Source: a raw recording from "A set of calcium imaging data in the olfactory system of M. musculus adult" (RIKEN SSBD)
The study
In vivo two-photon GCaMP imaging of the adult mouse olfactory system (sensory neuron cell bodies, their axon terminals in glomeruli, and mitral/tufted cells), comparing activity during nasal airflow and during odors at several dilutions.

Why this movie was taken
It is one recording of many, not chosen for its content. A living, tracheotomized mouse expresses the calcium indicator GCaMP3 in olfactory bulb mitral/tufted cells; that these are dendrites in glomeruli is inferred. Artificial sniffing runs at one cycle per 0.6 s (inferred). The odor, "Hex" 1:100 (hexanoic acid or hexanal, read from the file label), lasts 12 s. Stimulus times are not recorded; onset near 55 s is inferred, so offset would be near 67 s. Both panels show the same 223 x 24 µm strip, 0.66 µm per displayed pixel. Top: fluorescence in gray. Bottom: dF/F against the 48-53 s mean, blurred 4 µm: black no change, red to yellow to white increase, blue to cyan decrease. The 305 frames, 0.092 s apart, each average 3 scans and cover 48.0-75.8 s of 81 s. Detector offset, motion and bleaching are uncorrected.

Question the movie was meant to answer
Does mitral/tufted fluorescence change around the odor period or with the sniff cycle, and if so where, when and in which direction?

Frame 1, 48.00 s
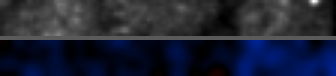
Mitral and tufted cells, the bulb's output neurons, are at rest here between odors while air is still drawn through the nose. Each typically sends a primary dendrite into one glomerulus, where its tuft receives glutamate from sensory axons that share one odorant receptor. Depolarization opens calcium channels and NMDA receptors and can fire dendritic spikes; GCaMP3 brightens as calcium rises. Periglomerular and short-axon cells inhibit the tufts and the sensory terminals, so an odor can lower calcium as well as raise it. Airflow alone can also drive sensory neurons, some of which are mechanosensitive, so each 0.6 s sniff may pace the tufts before the odor arrives near 55 s.

The resting indicator shows mottled neuropil, probably interwoven dendrites of two or more glomeruli, split by a dark gap that could be a glomerular border or a vessel. One small, very bright body might be a soma or a thick dendrite. Calcium signal sits near or slightly below the 48–53 s mean, lowest in the territory beyond the gap, around the bright body. That dip could be a quiet sniff phase or less spontaneous firing there, but slight tissue movement would look the same, and one frame cannot separate them.

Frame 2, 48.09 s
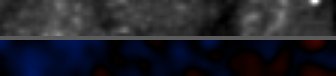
The tufts are still at rest, and nothing here yet counts as a response. Beyond the dark gap, the neuropil's calcium signal has returned from below the 48–53 s mean to about that mean, with faint patches just above it. The territory at the opposite end of the strip stays slightly below or dips a little further, so the two ends are not moving together.

If the recovery is real, one glomerulus's tufts may be receiving an airflow-driven volley at a different sniff phase from the others. GCaMP3 can begin to brighten within about 0.1 s, but it decays over several hundred milliseconds, so a sniff-driven rise should persist for several frames and recur every 0.6 s. The curved processes beyond the gap also look brighter and crisper, which a small shift in focus could produce. The earlier dip there was therefore brief, making a sustained drop in firing less likely than sniff-phase fluctuation, motion or noise.

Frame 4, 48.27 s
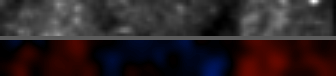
Mitral and tufted tufts in the two end territories are probably entering the active part of a sniff cycle, with no odor yet. Beyond the dark gap, calcium signal climbs from about the 48–53 s mean to clearly above it within 0.1 s and stays up, strongest around the curved processes. The opposite end goes from below the mean to modestly above it, about one frame later. So the ends seem to share a rise with a small offset, rather than moving independently as I suggested earlier.

The neuropil between them stays near or slightly below the mean. Its glomerulus may receive weaker airflow drive, or its tufts may be held down by periglomerular inhibition. That regional pattern, lasting over successive frames, fits GCaMP3 following synaptic input better than pixel noise, but a slight focus tilt could still mimic it. A fall followed by another rise near 48.8 s would favor sniff pacing.

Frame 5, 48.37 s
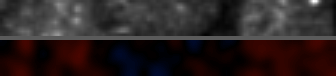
The tufts beyond the dark gap have probably just passed the crest of this rise. Their calcium signal eases within one frame but stays above the 48–53 s mean, and it is now spread more evenly rather than concentrated around the curved processes. The opposite end holds its modest elevation. If a brief airflow-driven volley has ended, calcium is being pumped out and buffered while GCaMP3 releases it slowly, so the signal should decline over several frames, as this partial fall would allow. A one-frame drop this small is also within the flicker seen so far.

The neuropil between the ends still averages close to the mean, with shallow low patches that have moved. The strongest of these, at the gap's edge, has disappeared. Such short-lived, shifting dips argue against steady inhibition of that glomerulus, which I raised earlier. Noise is likelier, or slight motion beside the dim gap, where small brightness changes give large fractional ones.

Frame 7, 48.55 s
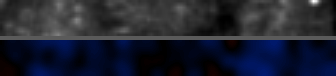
The tufts at both ends of the strip are now in the low phase of the fluctuation, still before odor. Their calcium signal drops from above the 48–53 s mean to about or slightly below it in one frame, then clearly below it in the next. The fall is deepest around the curved processes beyond the dark gap, while the middle neuropil dips only slightly. The low phase at 48.0 s has thus returned after roughly 0.55 s, close to one sniff, as expected if airflow volleys lapse and calcium is cleared between them. One cycle cannot establish that rhythm.

From crest to trough the fall takes about 0.3 s, over three frames, as I expected at 48.37 s. GCaMP3 decay times of about 0.2 s have been measured in heart muscle cells [PMC4630588], so the indicator can follow such a swing, and "below the mean" is only the trough of an oscillation around that mean. The tissue shifts sideways by no more than about 0.1 µm here. A pulse- or breathing-linked change of focus is harder to exclude; because of the tracheotomy, breathing need not follow the sniffs.

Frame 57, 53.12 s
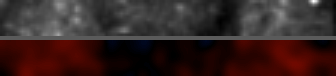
Tufts at both ends of the strip are still cycling with no lasting change in state, as expected before odor. Calcium signal there sinks to a trough near 52.76 s, passes through the 48–53 s mean and is clearly above it by 53.03–53.12 s. The tufts beyond the dark gap rise first, and the opposite end reaches a comparable level about one frame later, the order seen near 48.27 s. This trough comes about 4.2 s after the one at 48.55 s, or roughly seven 0.6 s sniffs, so sniff pacing gains support.

The middle neuropil again stays near the mean while both neighbors swing. A laser fluctuation or uniform focus shift should have affected it too, so the ends probably belong to glomeruli whose sensory axons are driven by airflow, while the middle one is weakly driven. The slight lag could reflect different arrival times of input. Breathing-linked motion that is uneven across the tissue remains possible.

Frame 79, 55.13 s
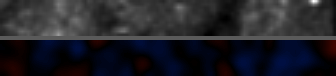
The end tufts complete another swing with no odor response yet, although the estimated onset at 55 s has just passed. Their calcium signal climbs from a deep trough at 54.58 s to clearly above the 48–53 s mean by 54.77 s, fades by 54.95 s, and is slightly below the mean from 55.04 s. This trough falls 1.8 s after the one at 52.76 s, three sniffs' worth, so airflow pacing gains further support. The middle neuropil again barely takes part.

This time the end opposite the dark gap recovers first by a hair, but in nine of eleven upswings since 48 s the tufts beyond the gap crossed the mean first, and on average they lead by about 0.04 s. Different arrival times of input in the two glomeruli therefore remain a good explanation, with noise reordering single cycles. The fall is about as quick as the rise, yet the tissue's sideways shifts carry no sniff rhythm, so they are unlikely to make these swings; focus changes are not excluded.

The latest low is shallower than 54.58 s, but within cycle-to-cycle variation. Odor may not have arrived, since it must still reach the epithelium, dissolve in mucus and trigger transduction.

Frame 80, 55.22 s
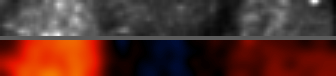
The tufts at the end opposite the dark gap have switched on, very probably the first odor response. In one 0.09 s frame their calcium signal jumps from about the 48–53 s mean to far above it, beyond any earlier swing. The same mottled processes brighten in place while the middle neuropil stays near its mean, so motion or laser fluctuation is an unlikely cause.

The rise fills a territory about 55 µm wide with an abrupt inner edge, a plausible size for a mouse glomerulus. Sensory axons sharing a receptor sensitive to this odor probably released glutamate there together, opening AMPA and NMDA receptors; tufted-cell excitation and electrical coupling between tufts may have spread the depolarization through the glomerulus.

The tufts beyond the gap also rise, but only about as much as in an airflow swing. Both rises come roughly when the next sniff is due, so an inhalation may have carried the odor in. Persistence over coming sniffs would confirm it.

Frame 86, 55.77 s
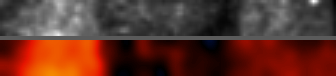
The first odor-laden sniff has probably now driven tufts at both ends of the strip through a full calcium transient. The strongly responding glomerulus climbs for two more frames, crests at 55.41–55.50 s, then eases back to about its 55.22 s level, still far above the 48–53 s mean. The tufts beyond the dark gap crest at the same time, well past the airflow-sized level I gave them at 55.22 s, so they too probably respond to odor, more weakly. They then lose about half of that rise within 0.2 s and stay above any pre-odor crest.

As the inhalation's volley wanes, glutamate release probably drops, helped perhaps by periglomerular GABA acting on sensory terminals and tufts, while pumps clear calcium. Both glomeruli keep residual signal on which the next sniff, due about now, could build.

The middle neuropil also leaves its resting level, creeping to about 5% above its mean over 0.4 s. It rises while its neighbors dim, so scattered light from them is unlikely. Its tufts probably receive a weak, slow input from this odor, although the patches carrying it are faint and shifting.

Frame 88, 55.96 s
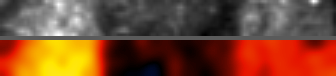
The tufts at both ends are being driven again, very probably by the second odor-laden sniff, which supports the response I called at 55.22 s. Calcium signal climbs over two frames, starting by 55.86 s, about 0.64 s or one sniff after the first jump. In the strongly responding glomerulus it builds on calcium left from the first volley, ending far above its 55.22 s level. The tufts beyond the dark gap had lost only about half of their first transient and rise at the same time, mostly in the first frame, regaining that crest. Receptor axons are probably releasing glutamate with each inhalation, faster than pumps and GCaMP3 can clear the signal in either glomerulus.

The small bright body changes little while the processes around it brighten. It may be a different, weakly responsive cell, or its indicator or the detector may be near saturation.

The middle neuropil's faint patches shift, but their average holds at about 5% above the mean. It does not climb with this second volley, so it is neither light from the neighbors nor a sniff-by-sniff response; a weak, steady input remains the likeliest reading.

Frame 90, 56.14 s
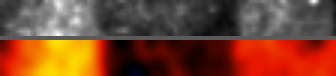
The tufts have just passed the crest of the second odor-driven transient, and calcium removal is probably beginning to outpace entry as the inhaled volley fades. The strongly responding glomerulus holds its high level through 56.05 s, then eases by 56.14 s. The tufts beyond the dark gap peak at 56.05 s and fall back to about their 55.96 s level. These crests come about 0.55–0.6 s after those at 55.41–55.50 s, matching the sniff period and strengthening the case for sniff-locked odor drive.

In the strong glomerulus, the side nearest the middle one dims least, while its core and outer flank fall by a similar fraction. Its dendrites may differ slightly in input or calcium clearance, but a one-frame difference could also be noise. At 56.05 s the raised signal briefly spreads a few micrometers into the dark gap, then retreats. The tissue moves sideways by less than 0.2 µm, so blurred light from the neighboring tufts, which weighs heavily in such dim tissue, explains that better than movement or recruitment of new dendrites.

The middle neuropil stays about 6% above its mean, with no sniff-locked rise.

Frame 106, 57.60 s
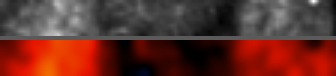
The tufts at both ends are still being driven sniff by sniff, and the lower signal now marks a trough between volleys rather than a fading response. Each sniff gives a crest, near 56.60 s and again at 57.14–57.24 s, and calcium falls to a low by 57.51–57.60 s. The two glomeruli begin to diverge. In the strong one the 56.60 s crest is the highest yet and the next is about a tenth lower, perhaps the first sign of adaptation or presynaptic depression. Beyond the dark gap the crests still creep upward, so about 2 s into the response its drive has not begun to fail.

Even in the trough, the strong glomerulus stays well above the 48–53 s mean and the tufts beyond the dark gap modestly above it, probably because each inhalation arrives before calcium and GCaMP3 have recovered. The processes dim in place, so motion is unlikely to explain most of the fall.

The middle neuropil keeps its small elevation, about 4–7% above the mean, without a sniff-locked rise or a dip. Its weak input therefore appears steady rather than tied to single inhalations; inhibition could also be holding down its response.

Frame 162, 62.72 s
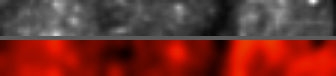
The strongest-responding glomerulus has adapted: about 7 s after the estimated odor onset, its crest near 62.63 s is below even its 57.60 s trough, and its 62.36 s trough is close to the 48–53 s mean. That trough falls about 4.8 s, or eight sniffs, after the last, so pacing persists while drive weakens. Receptor-cell desensitization through calcium feedback on transduction, depression at axon terminals, or growing periglomerular inhibition could each explain this.

The tufts beyond the dark gap keep a trough similar to that at 57.60 s and now crest higher than the strong glomerulus, so the loss is glomerulus-specific, and bleaching or reduced odor supply alone cannot explain it.

The middle neuropil has stepped up near 61.6 s, from about 6% to 14% above its mean, most clearly at two small structures. They may be juxtaglomerular somata or thick dendrites with slow, late calcium accumulation, though a focal drift could also have brought them into view. The middle now crests while the ends dip, near 62.36 s for instance, so its tufts may be driven, or released from inhibition, about half a sniff later.

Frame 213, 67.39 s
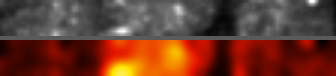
The middle glomerulus has become the most active of the three, roughly 12 s after the estimated odor onset. It climbs in stages: near 65.0 s its tufts double their signal within about half a sniff, so this activation began during the odor. They then pulse with each sniff, cresting at 65.38, 65.92 and 66.56 s, when both ends are in their troughs. After a low near 66.7 s they climb steeply from about 67.1 s to twice that level by 67.39 s, with calcium highest at the two small structures but raised up to the dark gap. I treated those structures as possibly separate late responders or focal drift; they now look like the leading parts of a glomerulus-wide response.

The strong early glomerulus falls to about the 48–53 s mean near 67.11–67.20 s, eight sniffs after its 62.36 s trough, and recovers only faintly. The tufts beyond the gap held most of their crest until 66.75 s and weaken at the next sniff. The middle climbs while its neighbors sink, so scattered light or laser drift cannot explain it. Slowly recruited receptor input could explain the earlier stages; slowly building glutamate signals have been seen in other mouse glomeruli, including to hexanoic acid [PMC8059884]. The last climb starts as the neighbors lose drive, at about the estimated offset, so a response to odor removal is likely. The half-sniff delay suggests later input or inhibition paced by its neighbors.

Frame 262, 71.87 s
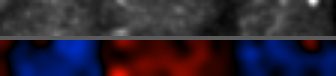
The middle glomerulus has passed through its largest response after the estimated odor offset and lost most of it, while the glomeruli at both ends have sunk below their pre-odor calcium level. Its tufts climbed to more than 60% above the 48–53 s mean at 67.84–68.30 s, over twice their level late in the odor, then fell to half by about 69.6 s. The surge began just as drive to its neighbors failed, so it looks like an OFF response. Rebound from lateral inhibition, or receptors freed from block as a high odor concentration falls, could cause it; juxtaglomerular cells that respond to odor removal are known in mouse bulb [PMC3578271]. The slow fade outlasts GCaMP3's decay, so residual odor or sustained firing probably maintained it. By 71.87 s the middle is only about 10% raised, and of the two small structures, only the one away from the gap still stands out.

The end glomeruli part company. The strong early responder drops below the mean from about 67.7 s. Beyond the gap, calcium dips near 67.7–68.3 s, then pulses above the mean again around 69–70 s before sinking. Both still fluctuate at the sniff period, but by now their crests reach only about the mean, and the inner part of the strong early responder stays below it throughout. Receptor adaptation or lingering inhibition could explain this undershoot. Uniform bleaching would not leave the middle and the bright body raised, but uneven bleaching or focal drift could contribute.

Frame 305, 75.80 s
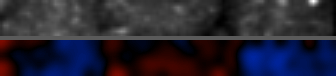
The glomeruli at both ends have not recovered: nearly 9 s after the estimated odor offset, their tufts are still paced by airflow but around a lowered calcium level. They reach a trough near 75.43–75.53 s, about 14 sniffs after the one near 67.15 s, then partly rebound by 75.71 s. Beyond the dark gap even this crest stays below the 48–53 s mean; in the strong early responder, only the outer part reaches it. Sensory input therefore probably still arrives with each sniff.

The middle tufts have continued to lose their late response, with patches now at or slightly below the mean. The small structure away from the gap remains raised, perhaps through slow calcium clearance or continued firing, though focal drift is possible.

Spike-driven afterhyperpolarization is now an unlikely sole cause of such a long undershoot; lasting adaptation or inhibition remains possible. The bright body has also fallen to about its mean, so bleaching or drift may contribute more than I suggested at 71.87 s.

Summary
Sensory axons sharing one receptor drive the tufts of mitral and tufted cells within a glomerulus, local interneurons shape that drive, and GCaMP3 reports the resulting calcium. From 48 to 55 s, tufts in the two end territories, probably separate glomeruli, fluctuated at the 0.6 s sniff period, those beyond the dark gap leading by about 0.04 s, while the middle one hardly did. At 55.22 s one end glomerulus switched on strongly. The other, beyond the gap, followed more weakly, and both were then driven sniff by sniff. The strong one peaked near 56.6 s and had largely adapted by 62.7 s; the other kept pulsing until about 67 s. The middle glomerulus rose by only about 5% at first, stepped up near 61.6 and 65.0 s, and gave its largest response, over 60%, at 67.84–68.30 s, after the estimated odor offset. It faded to half by about 69.6 s and was slightly raised at 75.80 s. Calcium signal at the ends finally fell below the pre-odor level.

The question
Largely answered. Fluorescence changes around the odor period clearly: it rises at both ends from 55.22 s, weakly in the middle within half a second, and surges in the middle from about 67.1 s. The abrupt onset and the loss of drive about 12 s later fit the inferred odor period, though no stimulus record confirms it. Three repeat trials of the same field show the same order: early and adapting, sustained, then a middle peak at 67.9–68.3 s. The ends decrease later (71.87–75.80 s), but uncorrected bleaching or focal drift may contribute. Sniff-period fluctuation is clear at the ends before odor (about ±7–9%) and larger during it. Sideways tissue movement has no such rhythm, though focus changes are not excluded. From about 61 to 67 s the middle pulses weakly, half a sniff out of step with the ends. Without a sniff record, phase relative to inhalation is unknown, and no odor-free control was available.

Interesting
1. The glomeruli followed three time courses to one odor: early and adapting, sustained, and late with an OFF surge. I am confident the courses differ, because they repeat across trials, but not why. Adapting and slowly building glutamate input both occur in other mouse glomeruli [PMC8059884], and some juxtaglomerular cells fire at odor offset [PMC3578271]. The surge, and the half-sniff offset before it, suggest that the middle tufts are held down by inhibition while their neighbors are driven; receptor block at high concentration is an alternative. Varying odor duration, diluting the odor, imaging sensory terminals and blocking GABA receptors would separate these.

2. The two airflow-paced glomeruli responded early and strongly, whereas the scarcely paced middle one responded late. Airflow drives sensory axons in only about half of glomeruli [PMC13116878]. Airflow-sensitive neurons might bring tufts closer to threshold, or the link may be chance, which three territories cannot exclude. Mapping many glomeruli with and without airflow, at varied flow rates, would test it.

3. Beyond the gap, calcium dips just after the response ends, pulses above the mean again near 69–70 s, and settles below it only near 72 s. This delay makes immediate afterhyperpolarization unlikely, leaving slow inhibition, reduced receptor drive, uneven bleaching or focal drift. The late drop recurs in all three repeats and spares the middle glomerulus, which argues against chance and uniform bleaching, so my confidence that it is physiological is moderate. Odor-free controls and a calcium-insensitive reference dye would decide.

